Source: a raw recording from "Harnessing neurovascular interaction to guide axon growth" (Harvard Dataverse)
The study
The authors grow microvessels from human brain endothelial cells (hCMEC/D3, unlabelled) and GFP-labelled human brain vascular pericytes in a collagen/hyaluronan hydrogel inside a microfluidic device, and test their barrier function. No neurons or axons are described in this assay.

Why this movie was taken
It is one of many fields from the barrier assay, which compares gels cultured with or without flow and dye given with or without thrombin. This gel is read from the file name as static culture, no thrombin; day 5 per the paper. 4-kDa FITC-dextran is perfused through the gel, outside the vessels, at 1 µL/min (file name; the paper states 2 µL/min). Grey is 488 nm fluorescence: GFP (bright cells) and dextran (diffuse) share one channel; dye-excluding cells or lumens would look dark. Single confocal plane, 61 frames, 59.9 s apart, 0 to 59.9 min; 0.82 µm/pixel. Time 0 is frame 1; perfusion onset is unrecorded. Smoothed, fixed contrast, gamma 0.7, not registered, so drift can move cells out of plane. An abrupt view change at frame 57 is an imaging artefact. Not every field need contain a lumen.

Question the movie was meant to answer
How does dextran fluorescence change over time across the field, and does it differ between the gel and any vessel lumens?

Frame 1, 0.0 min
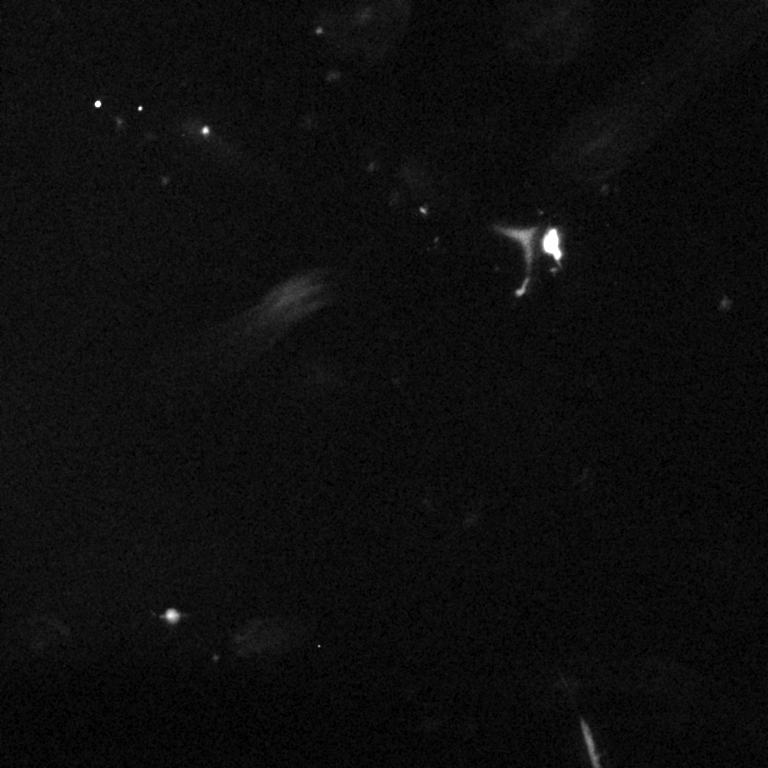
This gel holds two cell types of a brain microvessel. Unlabelled hCMEC/D3 endothelial cells can line tubes, and their junctions restrict passage between neighbours, though in other work this line forms only moderately tight barriers (PMC7449095). GFP-labelled pericytes normally lie against the outer wall, where they share basement membrane with the endothelium and help stabilise it (PMC9139243). The experiment challenges that wall from outside in: 4-kDa FITC-dextran enters the collagen/hyaluronan matrix, whose pores should let so small a tracer spread freely. A sealed lumen should then stay dark against a brightening gel, whereas leaky junctions would let it fill. Without thrombin to provoke endothelial contraction, this gel reports baseline tightness after static culture.

At present the matrix holds little dextran. It is faintly brighter on the side near the rounded pericyte, where a darker strip already borders it, so a trace of dye may have arrived. The signal is mostly cellular GFP. One pericyte extends branched processes beside an intensely bright, compact body, and another, partly in plane, is a thin spindle. The broad, streaky hazes are probably spread pericytes above or below the focal plane. A rounded body with short lateral projections may be a poorly spread or retracting pericyte, and the smallest bright specks could be cell fragments. Pericyte contact with a vessel cannot be judged yet.

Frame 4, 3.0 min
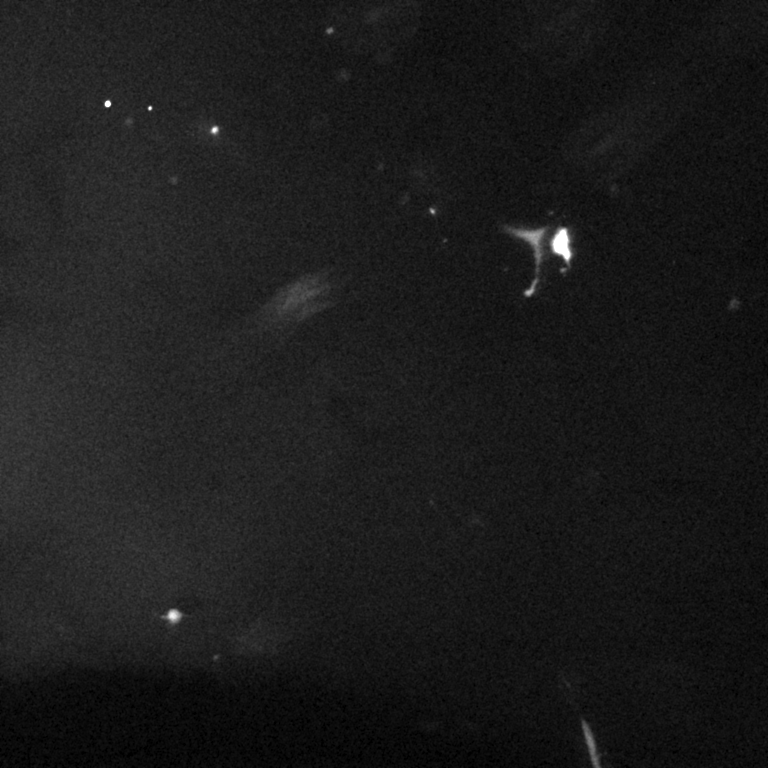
Dextran has begun to enter the matrix, faintly at first and then sharply between 2 and 3 min. It forms a gradient, strongest on the side near the rounded pericyte and falling off toward the branched one. Diffusion alone would carry a 4-kDa tracer only roughly 100 µm in a minute (from the coefficient in PMC3821608), so this reach over several hundred micrometres suggests that interstitial flow is helping.

As the dye rises, the gel also deforms: the branched pericyte and its neighbours sit about 7 to 8 µm away from the dye-rich side, most of it gained in the last minute, while the rounded cell moves less than 2 µm and the thin spindle barely moves. Perfusion pressure probably strains the soft gel, which is held more firmly near those lower cells. The hazy pericytes look fainter mainly because the gel around them brightens; the clearest of them keeps its GFP signal above the local background.

Beyond the rounded pericyte, a broad region excludes dextran along its border. Its width suggests a device wall or gel boundary, though a large lumen remains possible, so barrier function cannot be judged yet.

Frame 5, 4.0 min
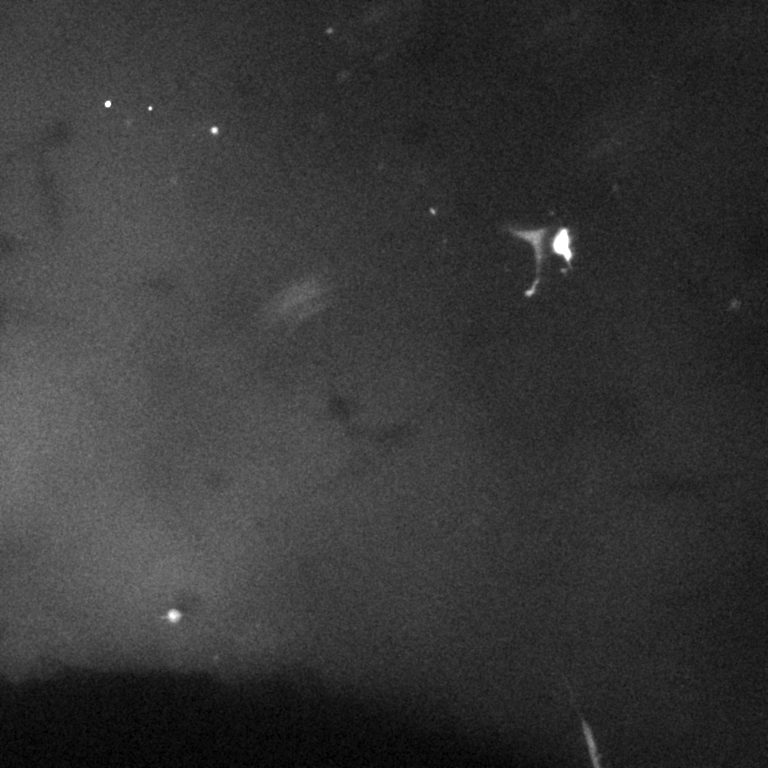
Dextran is now loading the matrix quickly, and the first dye-excluding structures stand out against it. The gel brightens much more than in the previous minute and the signal reaches past the branched pericyte. The far gel now holds about as much dye as the upstream gel did a minute ago, roughly 500 µm away, which diffusion alone could not manage and interstitial flow probably explains. The gradient still falls off in that direction, so supply continues from the same side.

Small dark patches and short, branching streaks, some tens of micrometres long, appear in the upstream gel, between the hazy pericyte and the rounded one, and right beside the rounded cell. They are probably unlabelled endothelial cells or short cords whose membranes exclude dextran; narrow lumens are possible, but no continuous tube or wall is resolved.

The broad dark region stays nearly black while the gel beside it brightens. Its border is ragged and curves away toward the spindle; a gel boundary and a large lumen both remain possible. The branched pericyte and its neighbours keep their shapes and stay about 8 µm displaced, so the gel is still held under strain.

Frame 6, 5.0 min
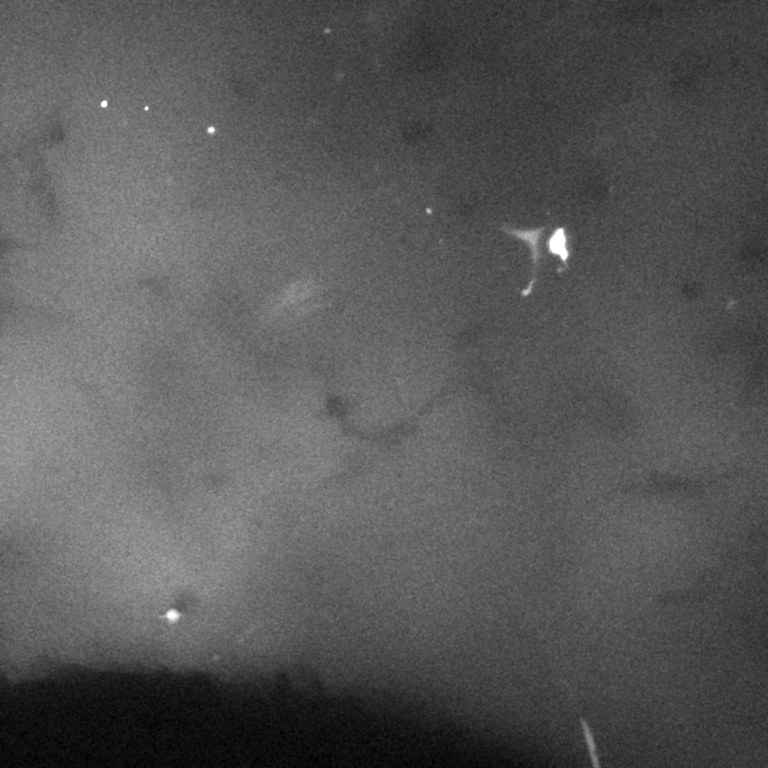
Dextran now fills the matrix on both sides of the branched pericyte. The far gel brightens strongly too, so the front has passed through the field, although a gradient from the upstream side remains.

The extra dye reveals more of the unlabelled cells. The patches between the hazy pericyte and the rounded one join into a curved strand roughly 150 µm long, with a compact body at one end. Spindles and spots also emerge in the far gel. Better contrast, not growth, explains their appearance within a minute. The strand is probably an endothelial cord or a long, thin cell; a lumen inside it is not resolved.

The branched pericyte and nearby specks shift together by about 3 µm back toward the dye-rich side, while the rounded cell moves less and the spindle barely at all. The gel is probably recoiling elastically as the perfusion load on it eases, though pressure is not reported here.

The broad dark region stays nearly black, with small dark projections along its border. Its identity remains open.

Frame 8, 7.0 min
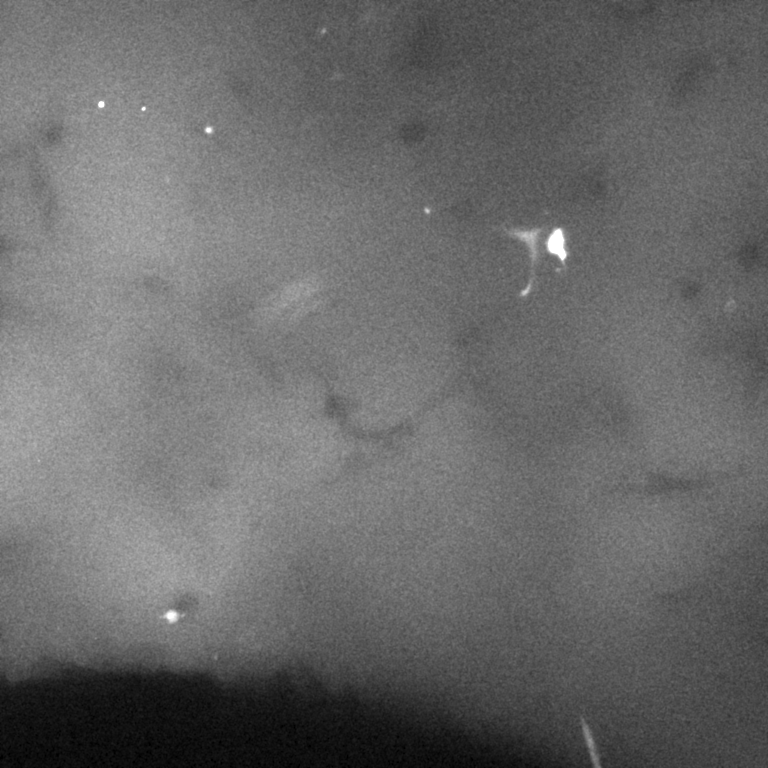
Dextran supply and spread through the matrix are now evening out. The far gel around and beyond the branched pericyte gains more signal than the already loaded upstream gel, so the gradient flattens but does not vanish, and filling is slower than the surge around 4 to 5 min.

Unlabelled cells keep excluding the tracer as their surroundings brighten. Rounded bodies roughly 15 to 25 µm across stand out in the far gel, and one lies beside the rounded pericyte, probably an endothelial cell with an intact membrane; contact between the two is possible but unproven. The curved strand also stays dark, with fainter extensions at both ends, but exclusion by cell bodies says nothing yet about junctions, because no lumen is resolved.

The branched pericyte and distant specks creep another 2 to 3 µm toward the upstream side, while the rounded pericyte and the spindle hold still. This shared movement fits continued gel relaxation rather than migration. The broad dark region remains nearly black.

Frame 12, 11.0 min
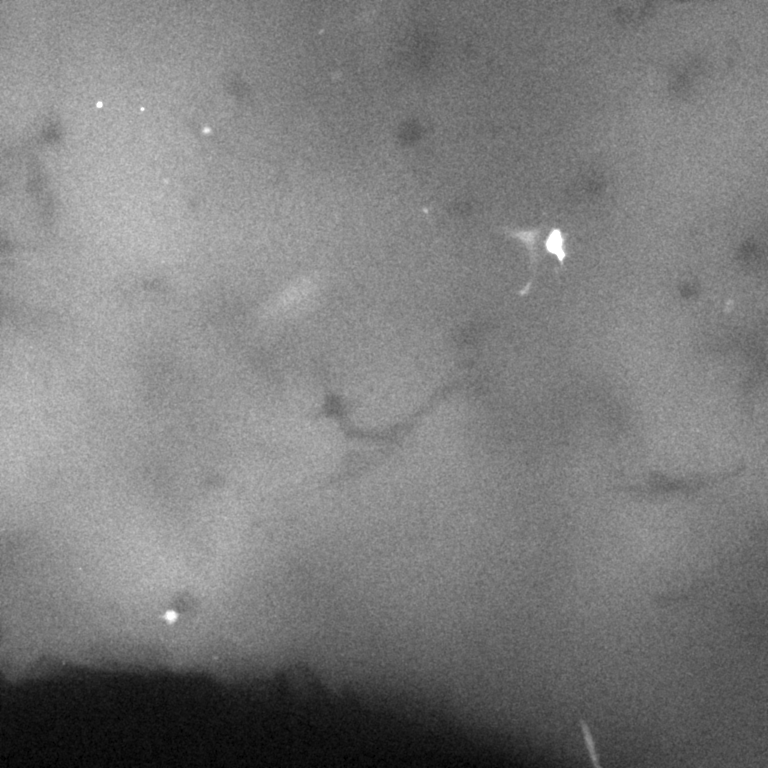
Dextran loading is slowing, but the matrix is still filling: over four minutes the upstream gel gains about a fifth and the far gel beyond the branched pericyte nearly half, with no new front. The far gel is therefore catching up, which flattens the upstream-to-downstream gradient, although patchiness and a weak gradient persist.

The unlabelled cells still exclude the tracer. The curved strand now shows a continuous arm toward the branched pericyte, which runs up to a faint dark body at its end, and a fainter side branch. The long spindle in the far gel reveals a thin extension. Rising contrast, perhaps with a slight focus change, explains this better than growth in four minutes. Branching fits an endothelial cord or a cell with long processes, but no lumen is resolved, so junctional tightness remains untested here.

The branched pericyte's descending process dims midway while its tip stays put, suggesting lost contrast or defocus rather than retraction. Gel movement is down to about 1–2 µm, so relaxation has nearly finished. The broad dark region stays nearly black, its identity unresolved.

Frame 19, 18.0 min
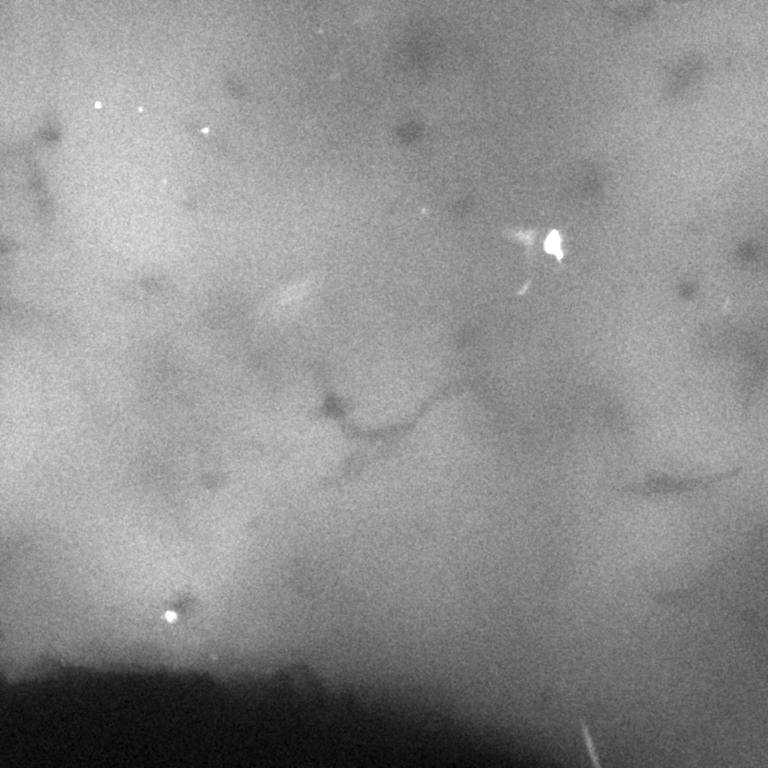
The matrix keeps accumulating dextran, more slowly: over seven minutes the upstream gel gains about a sixth and the far gel beyond the branched pericyte about a quarter, so inflow of tracer still exceeds its removal. The light and shaded patches keep their places. A 4-kDa tracer should even out differences of about 100 µm within minutes, so these patches are probably not leftover filling; out-of-focus cells, denser gel or uneven illumination are likelier.

The unlabelled cells keep their shapes and still exclude dye, including the curved strand, the far spindle and the body beside the rounded pericyte. Their membranes probably remain intact, but with no resolved lumen this still does not test junctions.

The broad region also stays nearly black beside loaded gel. Its interior shows only about 4–5% of the neighbouring gel's signal, falling off from the border exactly as at 11 min. Dye diffusing inward would broaden that profile, so this is probably scattered light. That argues against a freely leaking lumen and fits a solid device wall or a sealed space.

The branched pericyte's descending process fades further between its body and its stationary tip, again favouring defocus or lost contrast over retraction. It and distant specks drift only about 1 µm upstream, consistent with residual gel creep.

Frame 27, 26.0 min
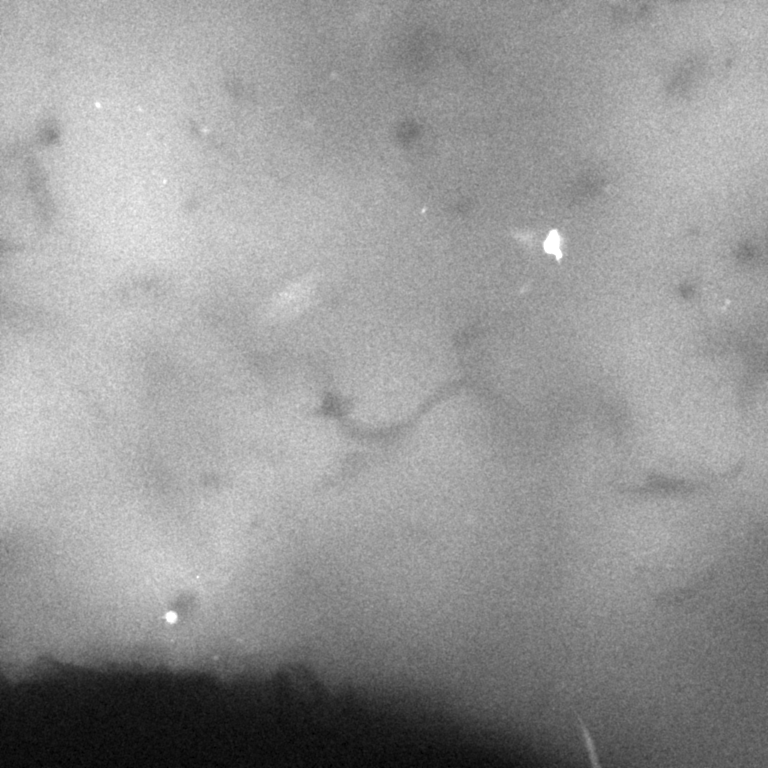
The matrix is still taking up dextran: over eight minutes it brightens by about a tenth everywhere, slightly more in the far gel, and keeps the same pattern of light and shaded patches. Inflow of tracer therefore still exceeds removal, and because the gain is nearly proportional across the field, the dye reaching the whole gel is probably still becoming more concentrated.

The broad dark region remains nearly black, so neither interstitial flow nor diffusion delivers much dye across its border. That still fits a wall or a sealed space, and no lumen is resolved to test junctions.

Cell outlines change mainly through a slow focus shift. The branched pericyte's process tip now fades along with several distant GFP specks, while the curved strand's arm toward that pericyte becomes clearer and the far spindle's extension looks fainter. Such mixed gains and losses, with positions kept, argue against coordinated growth or retraction. The rounded pericyte looks rounder, but focus could explain this too. The unlabelled cells still exclude dextran, so their membranes are probably intact.

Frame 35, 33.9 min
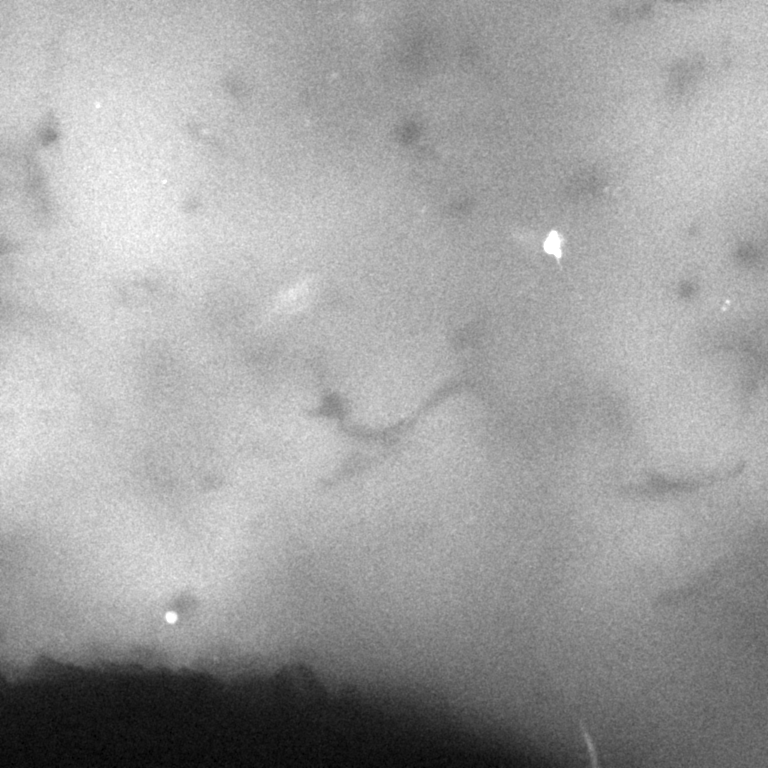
The matrix keeps gaining dextran at a slow, steady rate of a little over 1% per minute. The rise is about a tenth over these eight minutes and is shared by the upstream, central and far gel, while light and shaded patches hold their places. So even a gain fits a slowly rising dye level in the fluid feeding the whole gel, though a drift in illumination could contribute. The broad dark region remains nearly black along an almost unchanged border, so about half an hour beside loaded gel has delivered little detectable tracer across it.

The unlabelled cells still exclude dextran, and their changing outlines look optical. The far spindle's thin extension and the curved strand's side branch are clearer, while the branched pericyte's lateral process and several GFP specks fade. Bright points that appear above the rounded pericyte last a single frame and lie in different places each time, so they could be passing particles or detector noise but not one cell fragment coming and going. The rounded pericyte has lost its faint projections but stays put; retraction is possible, unproven. No lumen is resolved, so junctional tightness remains untested.

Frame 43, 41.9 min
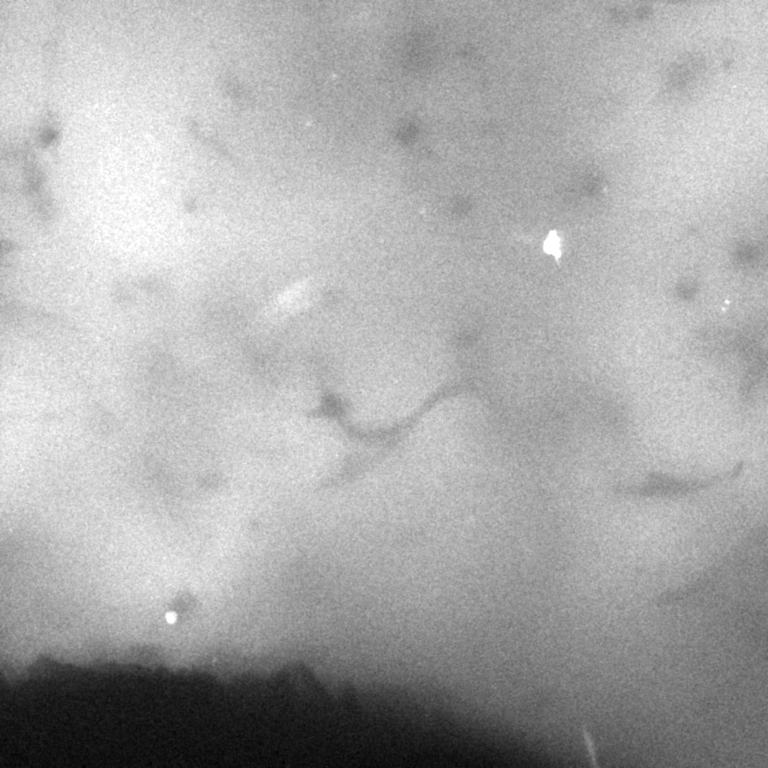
The matrix continues to load, gaining another 8–9% in eight minutes, again in nearly the same proportion upstream and in the far gel. Tracer inflow thus still exceeds clearance. The light and shaded patches hold their places despite eight more minutes for a 4-kDa tracer to even out, again favouring fixed optical or gel differences over unfinished filling.

The unlabelled cells still exclude dextran. The far spindle and its extension become sharper. A small dark spot between the curved strand and the rounded pericyte, already faintly present earlier, keeps its place, so it is probably a small cell or process rather than a new arrival. Meanwhile, two GFP specks in the upstream gel fade and others near far-gel cells are now distinct. With positions kept, this exchange fits continued slow focus drift.

The broad dark region stays nearly black. Its ragged border keeps its outline, and dye does not advance past it. With no lumen resolved, junctions remain untested.

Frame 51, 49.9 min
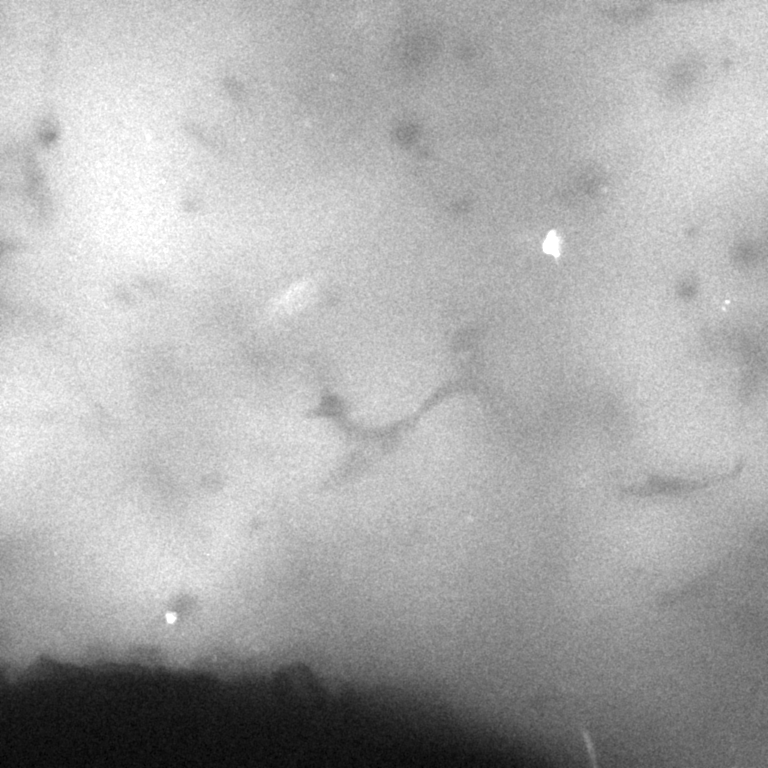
The matrix reaches its dextran plateau in this interval. The gel rises only another 1–2%, by about 46 min, and then stays flat both upstream and in the far gel. Supply and clearance of tracer are now probably nearly balanced, with the upstream gel still brightest and the same light and shaded patches in place.

The unlabelled cells keep their positions and still exclude dye. The curved strand's arm still runs up to the dark body at its end. They could be connected endothelial cells, but overlap in depth is equally possible. The branched pericyte's lateral process is now almost lost against the gel, and its bright body's short lower tail fades. Slow focus drift explains these changes better than growth or retraction.

The lobe on the broad dark region's border keeps its shape, so neither an attached cell spreading there nor active reshaping is in evidence. Dye still does not visibly cross the border, and with no lumen resolved, junctional tightness remains untested.

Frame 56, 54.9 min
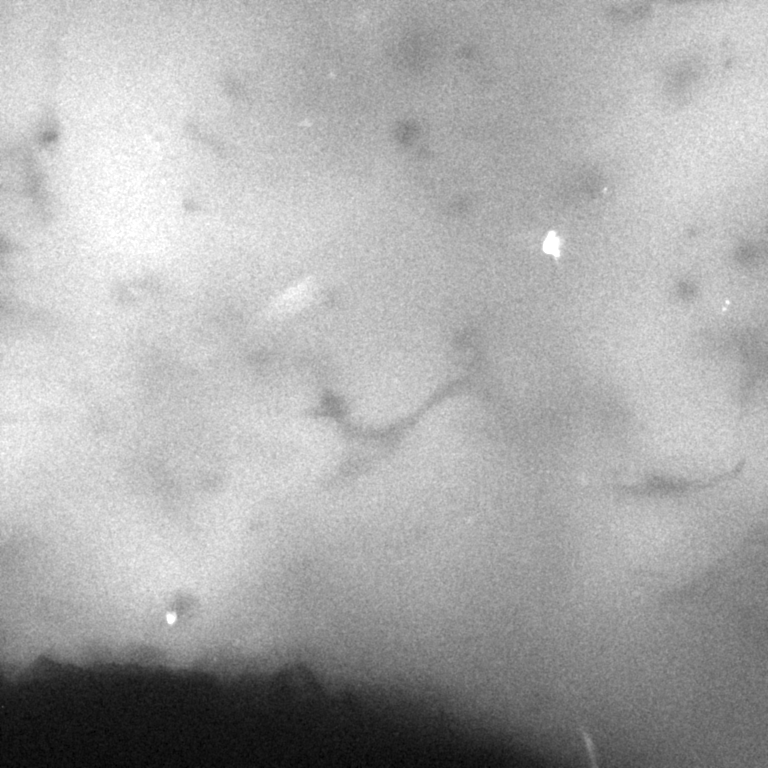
The gel stays at its dextran plateau. Over these five minutes, matrix signal shows no further rise anywhere and falls by no more than about 1%, and the light and shaded patches keep their places, so tracer supply and clearance are probably close to balanced.

The unlabelled cells hold their positions and still exclude dye, which fits intact membranes. The curved strand's arm still appears to meet the dark body at its end, though overlap in depth is not excluded, so a true connection remains unproven. The small dark spot between the strand and the rounded pericyte stays in place; its minute-to-minute flicker is barely larger than the image noise and reports no cell movement.

The lobe on the broad dark region's border is also unchanged. Dye does not visibly cross that border, and with no lumen resolved, this field still cannot test endothelial junctions.

